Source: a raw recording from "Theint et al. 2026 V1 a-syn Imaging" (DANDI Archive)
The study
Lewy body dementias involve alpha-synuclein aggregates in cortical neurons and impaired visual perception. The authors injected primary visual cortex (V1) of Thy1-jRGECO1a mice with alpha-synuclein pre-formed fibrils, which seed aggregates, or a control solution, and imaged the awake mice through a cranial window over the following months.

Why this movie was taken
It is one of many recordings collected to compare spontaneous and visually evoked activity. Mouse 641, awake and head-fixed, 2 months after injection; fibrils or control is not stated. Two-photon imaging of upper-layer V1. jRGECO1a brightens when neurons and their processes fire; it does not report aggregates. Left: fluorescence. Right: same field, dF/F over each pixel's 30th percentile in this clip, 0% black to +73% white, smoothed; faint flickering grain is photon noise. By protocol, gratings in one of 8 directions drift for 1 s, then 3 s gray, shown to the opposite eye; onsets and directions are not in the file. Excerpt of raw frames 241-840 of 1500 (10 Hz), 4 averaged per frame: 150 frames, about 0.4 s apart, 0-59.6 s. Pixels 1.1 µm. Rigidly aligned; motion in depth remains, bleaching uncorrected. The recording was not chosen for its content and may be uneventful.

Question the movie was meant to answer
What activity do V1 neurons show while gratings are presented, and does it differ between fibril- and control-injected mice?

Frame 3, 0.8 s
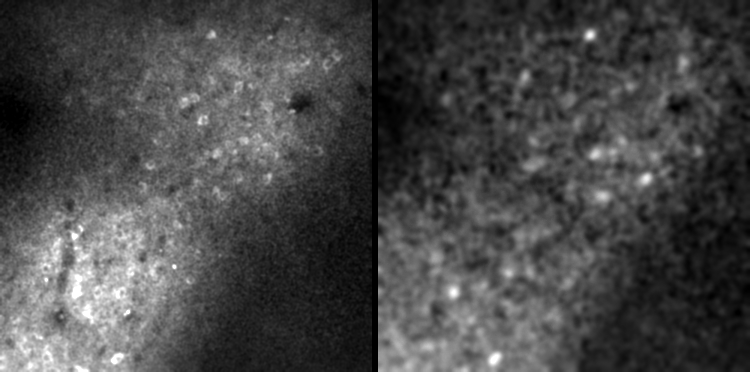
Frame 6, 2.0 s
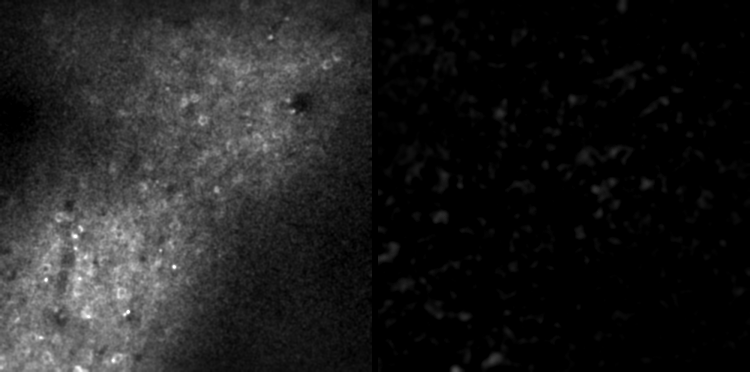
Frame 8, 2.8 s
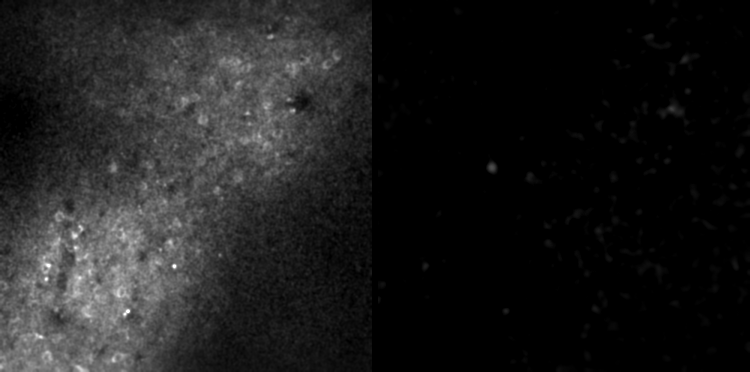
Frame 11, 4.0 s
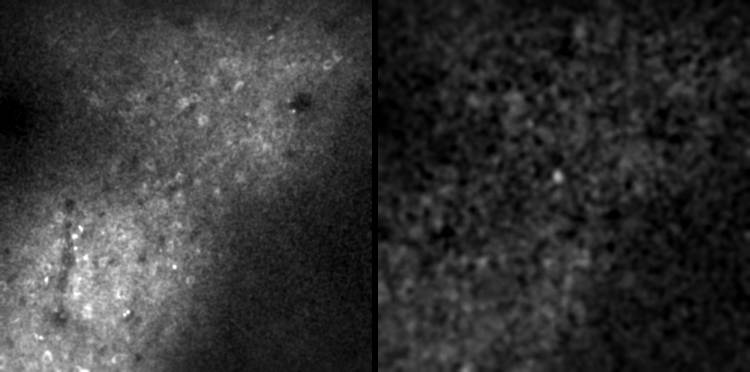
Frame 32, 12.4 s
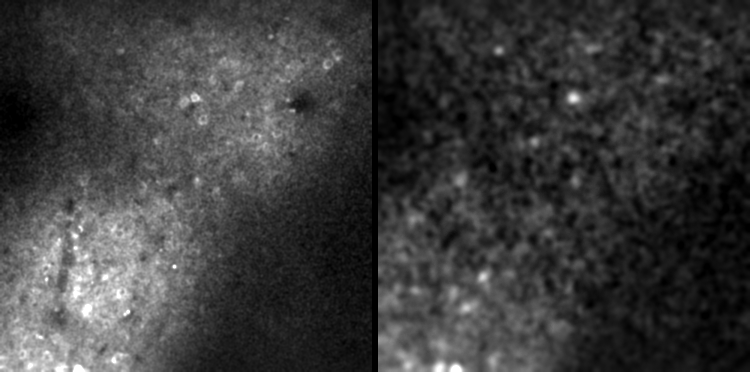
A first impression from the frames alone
One neuron responds on every fourth cycle throughout, as an orientation-tuned cell would. Seen in the kymograph: this soma is bright near 0.4-1.2, 16.4-17.2, 32.4-32.8 and 48.4-49.2 s, so on all four occasions 16 s apart. Other cycles are variable: strong near 8.8 and 24.4-24.8 s, moderate near 12.8 and 20.0-20.8 s, weak near 4.8 and 36 s, absent near 44 and 56 s. Inference: if the eight directions step in order through 360 degrees, cycles four apart share an orientation but move oppositely, so this would be orientation rather than direction preference. The order of directions is not known.

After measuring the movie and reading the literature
Cell bright every fourth grating, but not only
One neuron in a mouse's visual cortex brightened at all four gratings spaced 16 seconds apart, but it also answered several others, and the other cells in this movie tend to repeat their pattern every 32 seconds rather than every 16, which gives no support to the idea that gratings 16 seconds apart had the same orientation.

Limits first: the stimulus log, the later raw frames and the source paper were not available, so tuning cannot be measured.

The soma named by the reader does brighten. All 4 of 4 cycles 16 s apart are large, 25-33 points above its surround, against an off-window SD of 3.8. But 11 of 15 cycles pass threshold, and four others give 18-26. The isolated every-fourth pattern exists only after about 32 s. Period 4 reaches p=0.03 for this cell, but 3 of 60 cells do so by chance in the same measure.

The explanation offered was orientation tuning with directions stepped through 360 degrees. Then the cells active on one grating should be active again four cycles later (opposite direction) and eight cycles later (same grating). In this movie lag 8 is found (5 of 7 pairs positive, p=0.003 corrected for phase) and lag 4 is not (2 of 11, p=0.90). Cycles 0/8 and 4/12 are less alike than chance (mean r -0.26, p=0.004). Simulations show that lag 4 would be seen with power 0.69-1.00 if opposite directions gave at least half the preferred response. They also show that it would vanish in a wholly direction-selective population, so stepped order is unlikely rather than excluded. Mouse V1 superficial cells are reported to be weakly direction-selective.

The fixed-sequence inference is itself limited. It holds in 2 of 4 grating movies and 0 of 2 spontaneous ones; movies 627 and 641 at 1 month fail after correction, and a spontaneous movie is nearly as close (p=0.098 against 0.083). In this movie it depends on few cells: without the ten best the correlation is 0.03. The named cell repeats better at four cycles (0.75) than at eight (0.48), which goes against my reading of a simple eight-step sequence for this cell. At 1 month this mouse had 10 of 60 cells nominally at period 4.

Processing could contribute. Saturation in the left panel flattens peaks, averaging four frames removes fast detail, a rigid alignment leaves motion in depth, baseline percentile from this clip and uncorrected bleaching can favour early responses, and the 60 s excerpt holds under two passes of eight. Ring subtraction leaves a compact soma signal, so artefact alone is unlikely.

What remains: a responsive neuron that answers many gratings, with responses that differ between presentations. Both are familiar in layer 2/3 of mouse V1, including in this mouse line. Whether its tuning is broad or its early excitability was high, and whether arousal or adaptation removed the other responses, is untested. Nothing bears on fibrils.

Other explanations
(1) Stepped 45-degree order and an orientation-tuned cell (reader's reading), about 12%. For: 4 of 4 cycles large, own lag-4 correlation 0.75, and a fully direction-selective population would hide the lag-4 signal. Against: 2 of 11 lag-4 pairs positive, four other cycles with 18-26 points, weak direction selectivity expected in superficial layers. 
(2) Shuffled fixed order in which slots 0 and 4 share an orientation by luck, about 8%. For: lag 8 repeats. Against: slots 0 and 4 anticorrelated, mean r -0.26. 
(3) Mostly coincidence in a responsive cell, no tuning, about 12%. For: 3 of 60 ROIs by chance; response correlates with ring 0.48, global 0.36 and time -0.45. Against: the favoured responses stay at 25-33 throughout. 
(4) Artefact from motion in depth, saturation or neuropil, about 3%. For: 0.88 surround correlation and clipping. Against: compact soma spot after ring subtraction.

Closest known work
Nearest: PMC6181368 (passages read), single-cell and single-trial responses of Thy1-jRGECO1a V1 layer 2/3 neurons to gratings in 8 directions, with OSI. Same: indicator, area, stimulus class. Differs: anesthetized mice and known directions. PMC5955581 (passages read): tuned and untuned layer 2/3 neurons; direction explains only a small part of trial-to-trial variance, as the unstable slots here would suggest. PMC7092962 (passages read): mean OSI about 0.36 superficially and weak direction selectivity. PMC5030095 (passages read): locomotion raises V1 responses; behaviour is not in our file. PMC8643497 (abstract opening only): seeded cortical alpha-synuclein, intrastriatal injection. Left as new: nothing biological.

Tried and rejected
Left-panel soma amplitudes: saturated. Single-cell folding at 2-8 cycles: period 2 also gives p=0.028, so period 4 is not unique. Repeat in 627 and in 641 at 1 month: uncorrected best phases gave p=0.002 and 0.036; corrected they fail, so I withdraw my earlier 'clear' repeat in 627. Period-4 evidence against me: in 641 at 1 month lag 4 reached uncorrected p=0.002-0.016 at phases 3-4, and 10 of 60 cells reached p<0.05 at period 4 there, more than the 6 at period 8. Stand-alone period-8 counts do not separate stimulus from no stimulus: 6 of 60 in spontaneous 641, 6 in 432, 3 in 627. Aligning slot matrices between movies: best r 0.50-0.52 at two shifts, inconclusive. Slots 3 or 5 apart as opposite directions: uncorrected p about 0.02-0.04, not robust.

